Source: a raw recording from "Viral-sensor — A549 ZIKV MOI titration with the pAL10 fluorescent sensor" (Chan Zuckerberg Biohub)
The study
Live A549 human lung adenocarcinoma cells carrying the fluorescent Zika-virus sensor pAL10 were filmed on a Dragonfly confocal in one uninfected well (03) and in wells given Zika virus at MOI 5, 1 or 0.2, with 16 fields per condition. The collection is part of a viral-sensor timelapse effort. From general knowledge, not the record, such sensors are anchored in the endoplasmic reticulum and move into the nucleus once cut by the viral protease.

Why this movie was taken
It is one field of the uninfected control, for comparison with the infected wells. Left: sensor fluorescence (white). Right: label-free phase of the same field, one plane. There are 100 frames, 30 min apart, 0 to 49.5 h after the first frame; time since infection is not recorded for the experiment. Scale 0.412 µm per pixel. Fluorescence is a projection that may not span the full cell depth, shown with fixed contrast and gamma 0.7; the brightest parts can saturate. Bleaching, drift and focus are uncorrected. Fields of one well may overlap, so they are not independent replicates. The field was not chosen for what it shows.

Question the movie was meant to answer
Without virus, where in the cells is the sensor signal, and do its distribution, its brightness or the cells themselves change over about two days?

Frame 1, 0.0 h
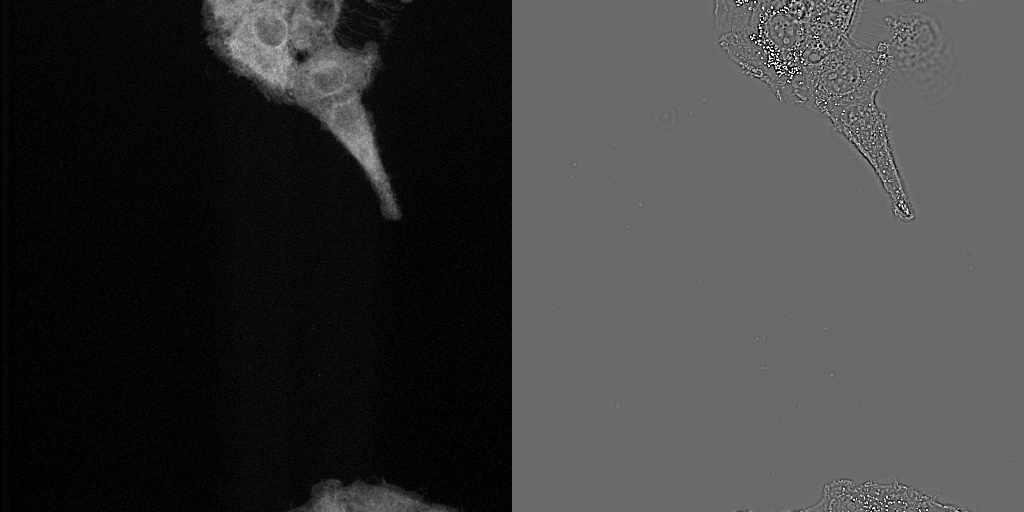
These A549 cells, a lung adenocarcinoma line of epithelial origin, hold the pAL10 sensor outside their nuclei, as expected if no viral protease has cut it. Sensors of this kind are generally tethered to the endoplasmic reticulum, whose membrane is continuous with the nuclear envelope; Zika's NS2B-NS3 protease works at that membrane, and cleavage would free the reporter to enter the nucleus. This uninfected well tests whether the signal stays put without virus through two days of growth, movement and possible stress.

At the start, sensor fills the cytoplasm of the clustered cells, while at least two nuclei stand out as dimmer ovals, each outlined by a brighter rim. That fits ER and nuclear-envelope anchoring, although this resolution cannot exclude some soluble cytosolic sensor. The cells are sparse and well spread. One extends a long, tapering process with a blunt tip onto bare substrate, either a leading protrusion or a tail not yet retracted; a still frame cannot say which. Fine strands beside the cluster are probably retraction fibres left by a withdrawing edge. Phase also shows a blurred, granular body next to the cluster with little sensor signal, perhaps a rounded or loosely attached cell outside the focal plane. Another spread cell enters at the opposite edge.

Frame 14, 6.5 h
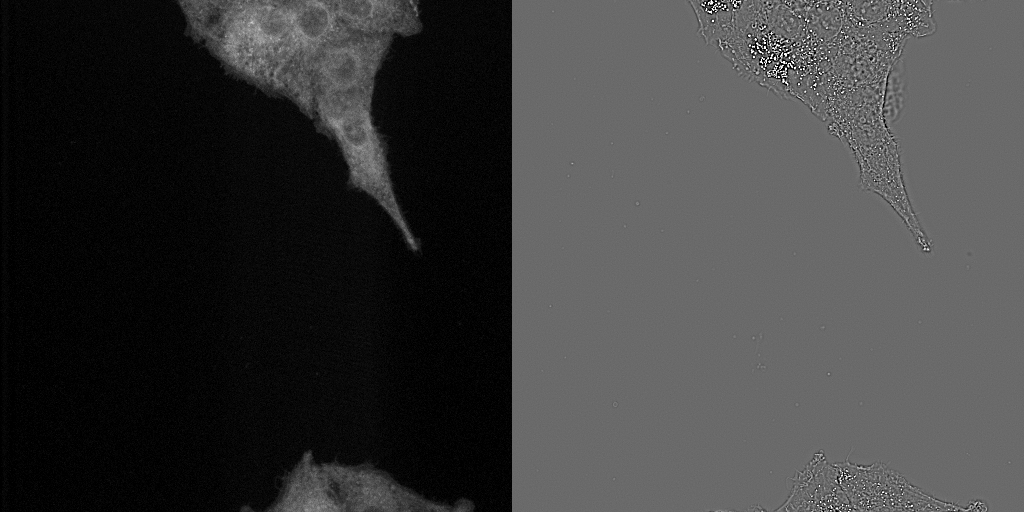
The sensor stays outside the nucleus while the cells crawl and change shape, so these movements alone do not mimic cleavage. The long process belongs to a separate spindle-shaped cell: by 1 h its own dim nucleus is clear, with a dark seam between it and the cluster. At 1-3 h this cell is narrow and brighter, probably because its cytoplasm is thicker in projection rather than because it made more sensor. A brighter patch on the cluster-facing side of its nucleus at 2-3 h fades, perhaps locally crowded ER.

Between 3 and 5.5 h the cell pushes its tip outward and broadens against its neighbour, losing the seam and dimming as it spreads. By 6.5 h the tip has thinned and drawn back slightly, and the nucleus has shifted back toward the cluster. That favours alternating protrusion and contraction over steady migration. The cluster closes its internal gap and covers the fibre-marked margin by 1.5 h, as a compact, nucleated cell beside it flattens; a division just before filming would fit, but none is seen. An opposite cell pulls in at 3 h, leaving a fan of retraction fibres, and covers that ground again by 3.5 h: rounding at the field edge or a brief contraction. I see no death.

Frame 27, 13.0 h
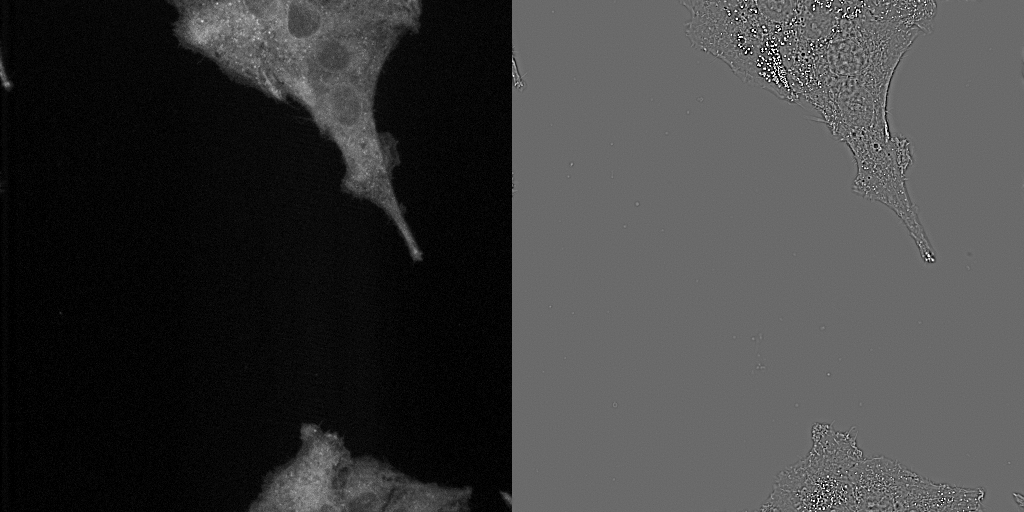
The spindle-shaped cell is being pulled between its anchored tip and the cluster. Its nucleus moves about 10 µm toward its neighbours, while the tip holds near its old site and ends only a few micrometres farther out. The process therefore behaves more like an adherent tail under tension than a leading front. From 11 h, thin ruffles open along its neck, and by 13 h one forms a broad, dim lamella, where cytoplasm is shallow and ER probably sparse.

On the opposite margin a cell probably divides. By 9 h it has domed and drawn in, leaving short retraction fibres, and at 9.5 h two rounded, phase-dark bodies sit at the field edge with bare, fibre-covered ground beside them. By 10.5-12 h two cells respread there, each gaining a rimmed, sensor-poor nucleus, so any lost exclusion is brief. The field edge hides the chromosomes and furrow.

The sensor still stays out of the spread cells' nuclei. Small bright puncta become clearer in the cytoplasm from about 10 h; they could be crowded ER or sensor in lysosomes, but a focus change could also reveal them, and they are not nuclear entry. The cluster's free margin bulges and withdraws, while its phase-dense granules, perhaps lipid droplets or lamellar bodies, regroup near that edge. The blurred body beside the cluster is gone, consistent with loose attachment. No death is visible.

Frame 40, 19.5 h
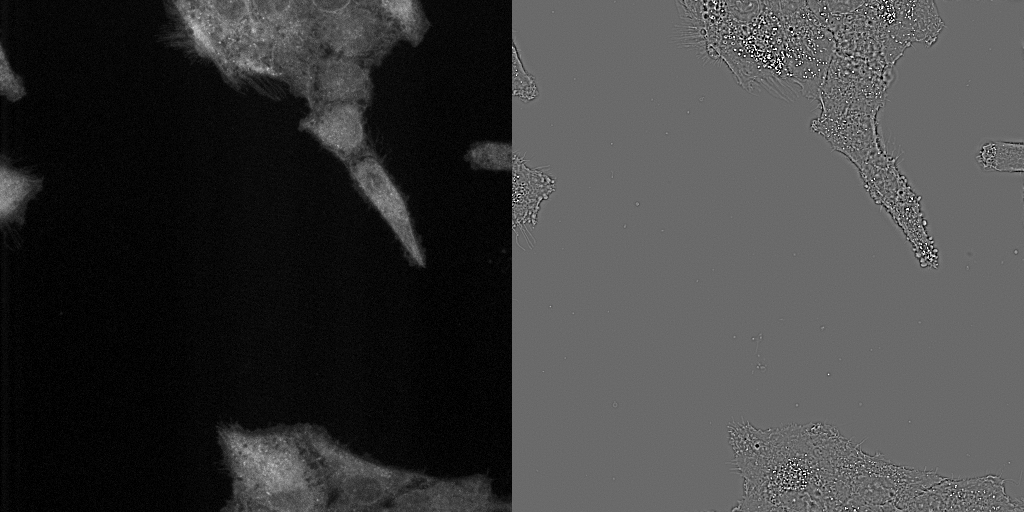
The spindle-shaped cell finally lets go of its tail and probably divides, and the cluster cell behind it follows. Its nucleus creeps tipward until 16.5 h. At 17 h the whole process has been withdrawn about 35 µm, leaving a track of retraction fibres out to the old tip; phase shows a compact body, and the smooth nuclear oval is replaced by coarse sensor clumps around dark gaps, as expected of ER pushed aside by condensed chromosomes. By 17.5 h a body with a small, rimmed nucleus is respreading along those fibres, and by 18 h this tapered cell holds almost the same tip again, with a compact, bright cell behind it that is probably its sister. Metaphase and furrow fall between frames.

At 18.5 h the neighbouring cluster cell, which had an oval nucleus at 18 h, is rounded around an irregular sensor-poor mass, rimmed by bright puncta. By 19-19.5 h two bodies with a seam stand in its place, so this too is probably mitosis.

The tapered cell keeps a dim, rimmed nucleus, as expected for uncut sensor. The compact cells show no clear nuclear exclusion, probably because thick cytoplasm overlies their nuclei in projection, so nuclear signal there cannot be judged. At 19.5 h the cluster's margin has drawn back over many retraction fibres. The opposite cells push out a lobe at 15-16 h, then spread into that space.

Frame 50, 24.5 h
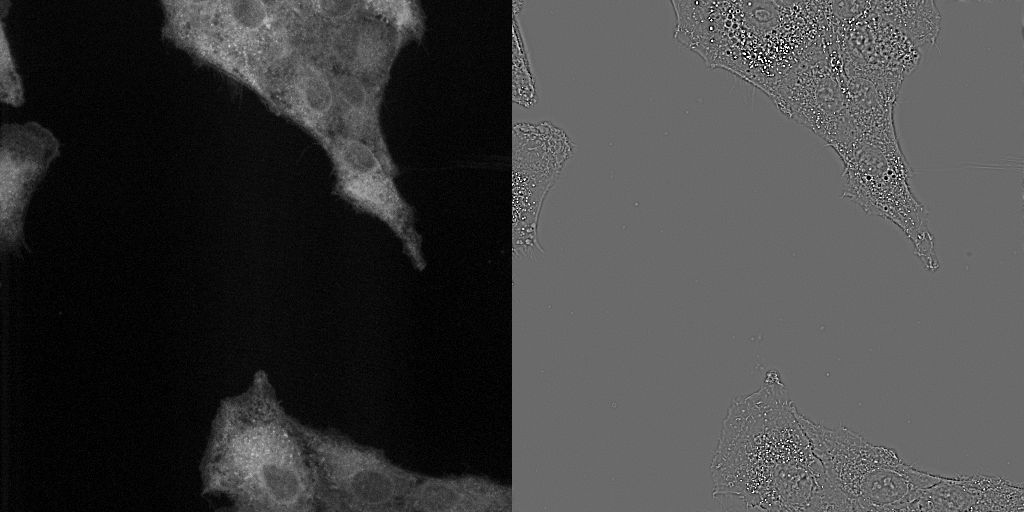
The compact cell flattens back into the cluster and reveals its nucleus, as a newly born daughter would. A rimmed oval appears in it by 20.5-21 h, and from 21.5 h another shows in the cluster cell just behind, where the second division took place. Thick overlying cytoplasm, not nuclear entry, therefore best explains why exclusion was hidden. Its tapered neighbour closes the cleft by 20.5-21 h, and its nucleus ends about 10 µm nearer the cluster while its tip stays anchored. A brighter patch on the tip side of that nucleus is probably thick, ER-rich cytoplasm. The cluster's edges become smooth and concave, suggesting shared actomyosin tension.

Another cell approaches, then retreats more than 30 µm between 20.5 and 21 h, leaving retraction fibres. It returns with a fan-shaped lamella at 23 h, appears to touch the tapered cell at 23.5 h, still holds on by a thin strand at 24 h, and is gone by 24.5 h. Contact repulsion could explain the second retreat, but a gap was visible before the first.

The opposite cells extend a narrow protrusion into open substrate. Their nuclei also remain sensor-poor.

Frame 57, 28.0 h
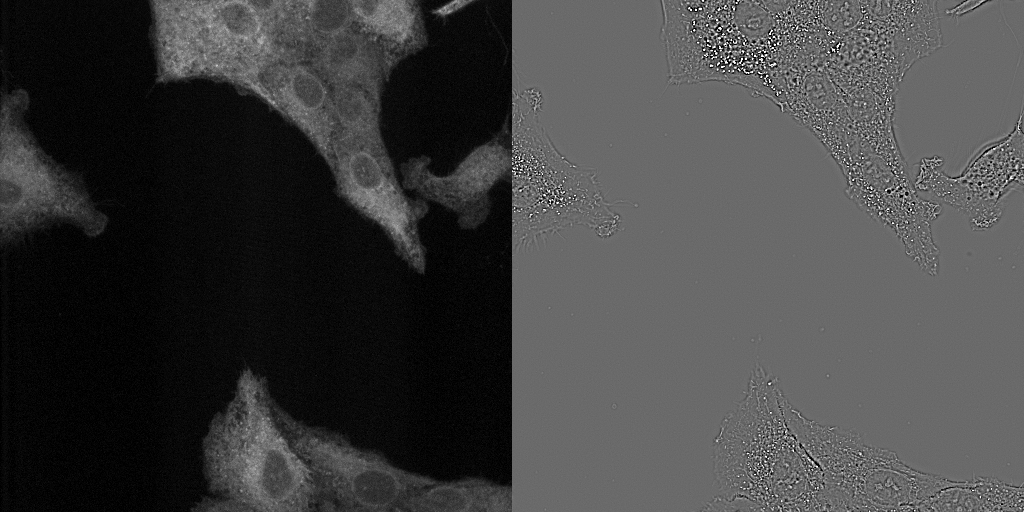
A neighbouring single cell cycles rapidly between protrusion and retraction while the cluster holds its anchors, so motility again occurs without nuclear sensor entry. Between 25.5 and 26 h its front advances about 25 µm as a broad, dim lamella, probably actin-driven. By 27 h the front has collapsed to a point trailing retraction fibres, consistent with contraction around surviving adhesions; at 28 h it opens a new blunt lobe. When its nucleus comes into view, it is sensor-poor.

The cluster spreads one corner by over 15 µm. From 27 h that corner stays pinned with a smooth concave edge beside it, supporting shared tension. The tapered cell's nucleus moves about 7 µm toward its still-fixed tip. Cells across its free flank come and go, and one has reached within a few micrometres by 28 h; contact is unresolved.

Nuclear rims look sharper in the cluster, probably from flatter cells or focus rather than relocalised sensor. I see no mitosis or death.

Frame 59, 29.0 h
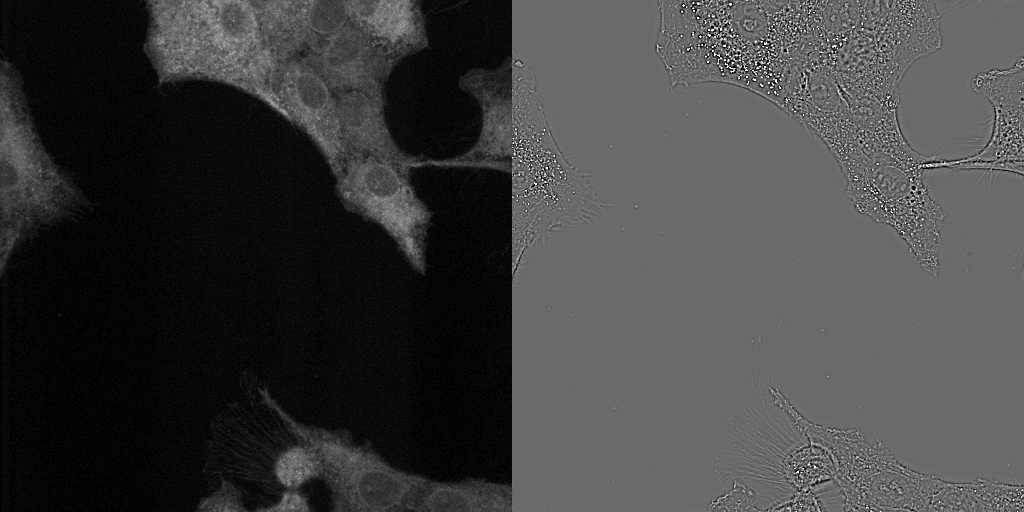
A cell on the opposite margin is probably dividing, the clearest division so far. At 28 h it is spread, with a dim oval nucleus. By 28.5 h its body has contracted, leaving a fan of retraction fibres, and irregular sensor-poor patches replace the oval, perhaps condensed chromosomes excluding ER. By 29 h two rounded bodies sit joined at a narrow neck, consistent with cytokinesis; the second is cut off by the field edge. Apoptotic fragmentation is less likely but not excluded. The visible body shows no clear nuclear exclusion, probably from rounding and mitotic envelope breakdown, so division can briefly make exclusion unreadable without virus. It is an even glow rather than a nucleus brighter than its cytoplasm, so it does not look like cleaved reporter collected in a nucleus.

The roaming neighbour now appears to touch the tapered cell at 28.5 h. Its body then withdraws, drawing out a thin strand over 20 µm long, which suggests adhesion resisting contraction. The tapered cell's nucleus moves about 8 µm tipward while its tip stays fixed. Nuclei of the spread cells remain sensor-poor.

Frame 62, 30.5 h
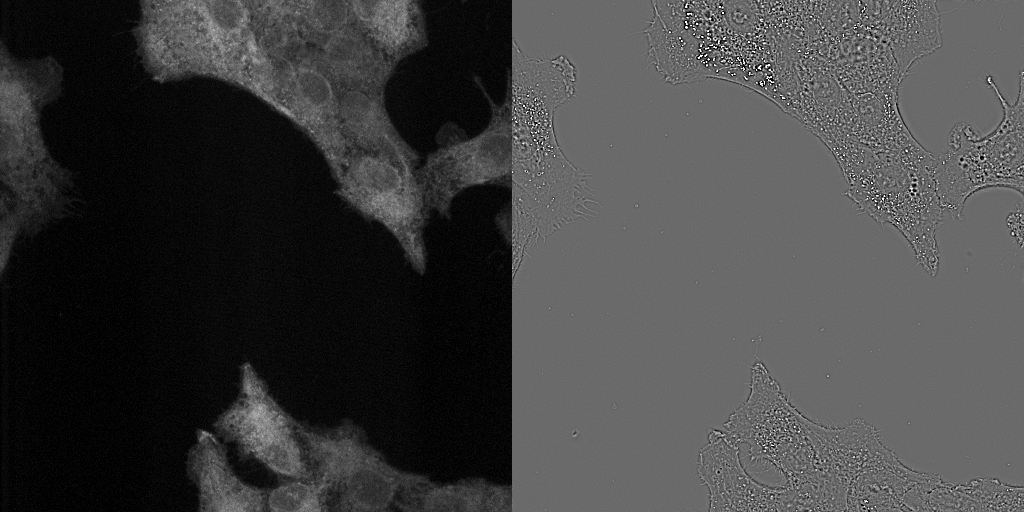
The division resolves into two nucleated cells, which strongly supports cytokinesis over the apoptotic alternative. By 29.5 h the rounded body has already elongated and shows a rimmed, dimmer oval. It sends a process to the tip of the old retraction fibres, then broadens across them through 30.5 h. The second daughter is probably the compact cell just beyond the former neck: it stays low, and its sharply rimmed nucleus is clear at 30 h. Nuclear envelopes with ER sensor outside them are therefore rebuilt within about an hour of the 28.5 h rounding. The first daughter's brighter cytoplasm is probably thickness, not new sensor.

Daughters commonly respread along adhesions kept through mitosis, and the vanishing fibres fit that for the first daughter. But another cell, already present beside the rounded pair at 29 h, extends a process over a different part of the fan, its tip briefly bright at 30 h, so vacated ground is also open to neighbours.

The roaming neighbour's strand persists at 29.5 h, then a broad, dim lamella opens there at 30 h. By 30.5 h its body has followed and abuts the tapered cell, so contact does not always end in retreat. The tapered cell's nucleus is less distinct, probably from focus or overlying cytoplasm, while its tip stays anchored.

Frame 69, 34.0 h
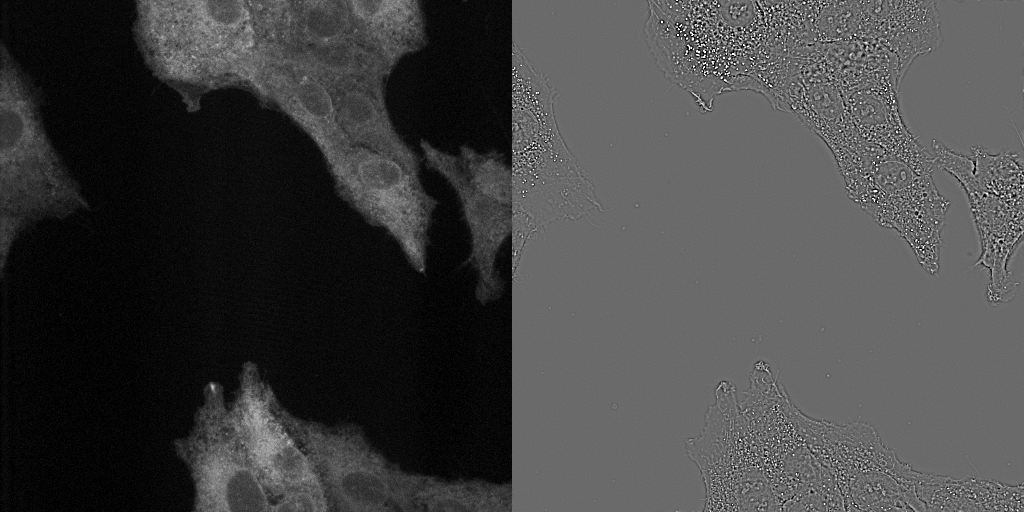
The daughters rejoin their neighbours as an epithelial-like sheet with clear nuclear exclusion, strengthening the view that mitosis disturbs the sensor pattern only temporarily. The bare gap between the first daughter and the neighbour that spread over the fan closes by 31.5 h. By 34 h both daughters have small, rimmed, dimmer nuclei, while the neighbour shows a larger, darker oval, more like an established interphase nucleus in a flatter cell. All three fit uncut sensor. The neighbour extends a finger with a bright tip, probably a thick or folded edge rather than cleaved sensor.

The roaming neighbour's contact is again temporary. It narrows to a bridge by 31-31.5 h and to thin strands by 32 h; from 33 h a slender cell lies alongside, separated from the tapered cell by a gap. Contact repulsion or contraction would fit, but a second cell or process also enters from 31 h, so the slender cell's identity is uncertain.

The tapered cell stays anchored, and its rimmed nucleus sharpens again without shifting, supporting focus or overlying cytoplasm as the reason it blurred. Late on, the cluster's free corner puts out a small protrusion.

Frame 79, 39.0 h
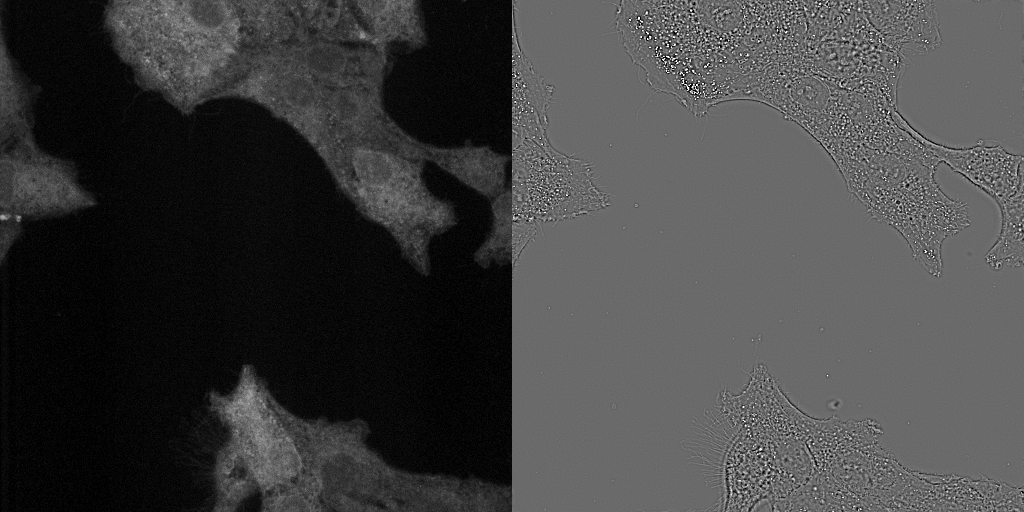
The edge cell facing the cluster's free corner runs through what is probably another division, with the rounded stage hidden beyond the field. It is still spread, with a sensor-poor nucleus, at 35 h. By 35.5 h it has withdrawn, leaving a fan of retraction fibres, and by 36.5 h two lobes respread over them. This matches the earlier division's pace, but simple contraction and re-extension also fits. A bright granular clump about 10 µm across stays at the old margin, perhaps a torn fragment or debris, and is not nuclear sensor.

Beyond the tapered cell, two overlapping cells separate their behaviour. At 35 h one has contracted into a rounded, phase-bright body above retraction fibres, perhaps for mitosis; the other, probably, sends out the process that reaches the cluster by 36 h. By 39 h this is a concave-edged bridge, suggesting adhesion under tension. The tapered cell adds a side lobe but keeps its anchored tip.

Between 38.5 and 39 h the daughters' neighbour, the cell that had spread over the vacated fan, probably enters mitosis: its smooth, rimmed nucleus gives way to an irregular sensor-poor patch, as condensed chromosomes would leave, and its edge pulls in from a fan of fibres to a domed, granular margin. Death or simple contraction is less likely. Nuclei still readable elsewhere show no sensor gain.

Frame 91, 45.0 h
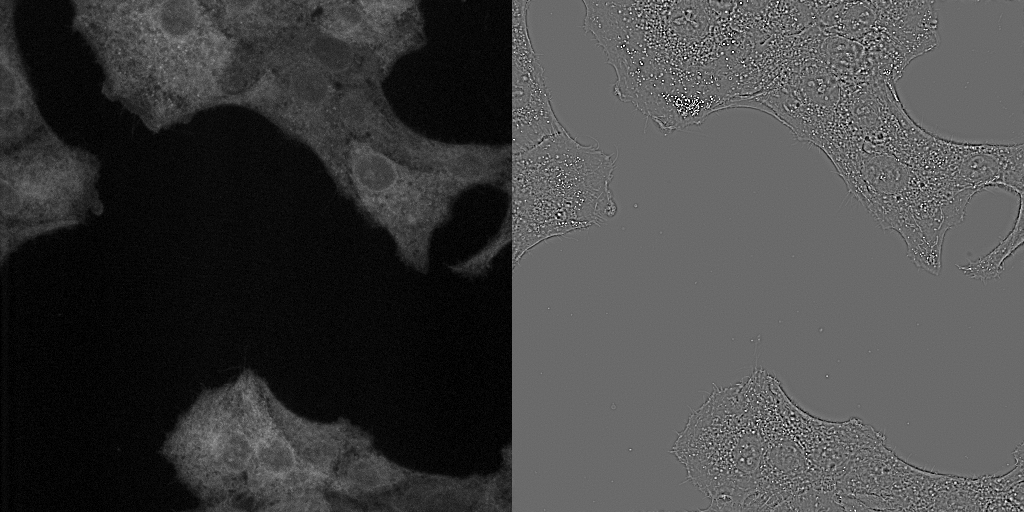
Mitosis now sweeps through the daughters' group. The neighbour that rounded at 39 h was viable: at 39.5 h one body presses against the first daughter and a second dome sits at the field edge across a sharp phase junction, so it has probably divided. By 40 h a ragged lobe recrosses the retraction fibres, and by 41 h it is a broad cell. The spread cell on the daughters' other flank goes next. At 40.5 h it is a rounded, spindle-shaped body with a bright phase outline, short fibres and an irregular sensor-poor centre; at 41 h a cleft and a thin, sensor-poor bridge separate two bodies. The cleft is thus probably cytokinesis rather than a broken contact. A rimmed nucleus shows in the outer body by 41.5-42 h, and the gap narrows and closes by 44-45 h. Within the cluster, another cell rounds inside a dark moat at 39.5 h and refills it, perhaps a further mitosis.

By 45 h the sheet is flatter and dimmer, with several sensor-poor nuclei, consistent with thinning cytoplasm and uncut sensor. The edge cells facing the cluster also rejoin, losing the bright clump between their lobes. The cluster's long-pinned corner advances about 15 µm, mostly at 42-43 and 44-45 h, so its adhesions probably turn over after all. The tapered cell keeps its anchored tip and rimmed nucleus, while the neighbouring bridge widens and its trailing lobe thins into a curved tail.

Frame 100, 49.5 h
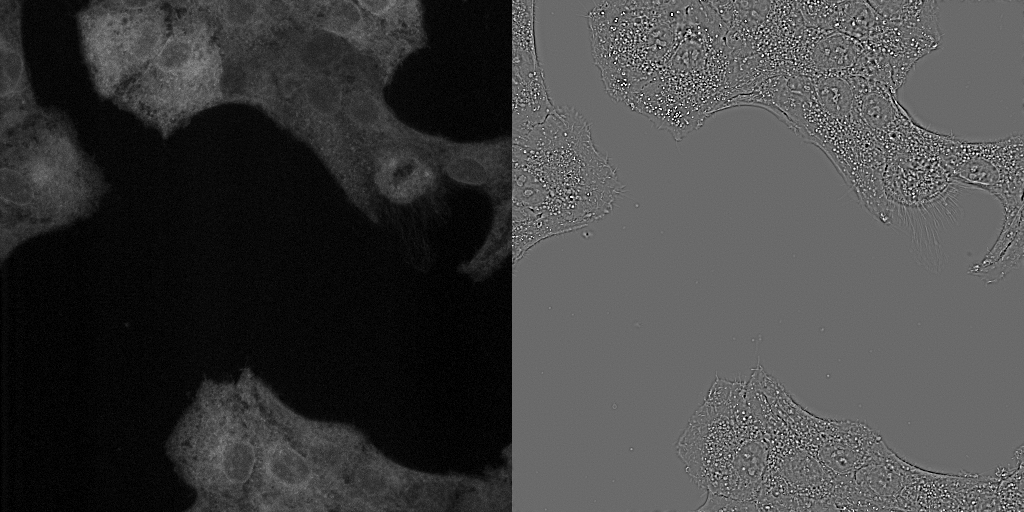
Two cells enter probable mitosis in succession, and the first gives the most complete division sequence so far. The cluster's corner cell is spread with one sensor-poor nucleus until 46.5 h. By 47 h it has contracted around an irregular sensor-poor mass, probably condensed chromosomes, leaving a broad fan of retraction fibres. By 47.5 h there are two separate rounded bodies, and at 48 h they flank a dark cleft, respreading over that fan. A faint rimmed nucleus shows in one daughter by 48-48.5 h and in both by 49 h, so nuclear exclusion returns within about 1-2 h of rounding. Their brightness probably reflects thickness, and phase granules occupy both.

The tapered cell finally abandons its long-held tip, about 32 h after it first respread there: between 49 and 49.5 h it rounds up, pulling back about 30 µm and leaving fibres toward the old anchor. Its smooth nuclear oval is replaced by an irregular dark bar, probably condensed chromosomes excluding sensor-bearing membrane. If so, its birth near 17.5 h and this rounding bracket roughly one cell cycle. The movie ends before division can be confirmed.

Across this uninfected field, no readable interphase nucleus shows lasting sensor gain over 49.5 h. Cells keep moving and dividing; average cell brightness falls by about 40% as they spread, though bleaching prevents judging expression.

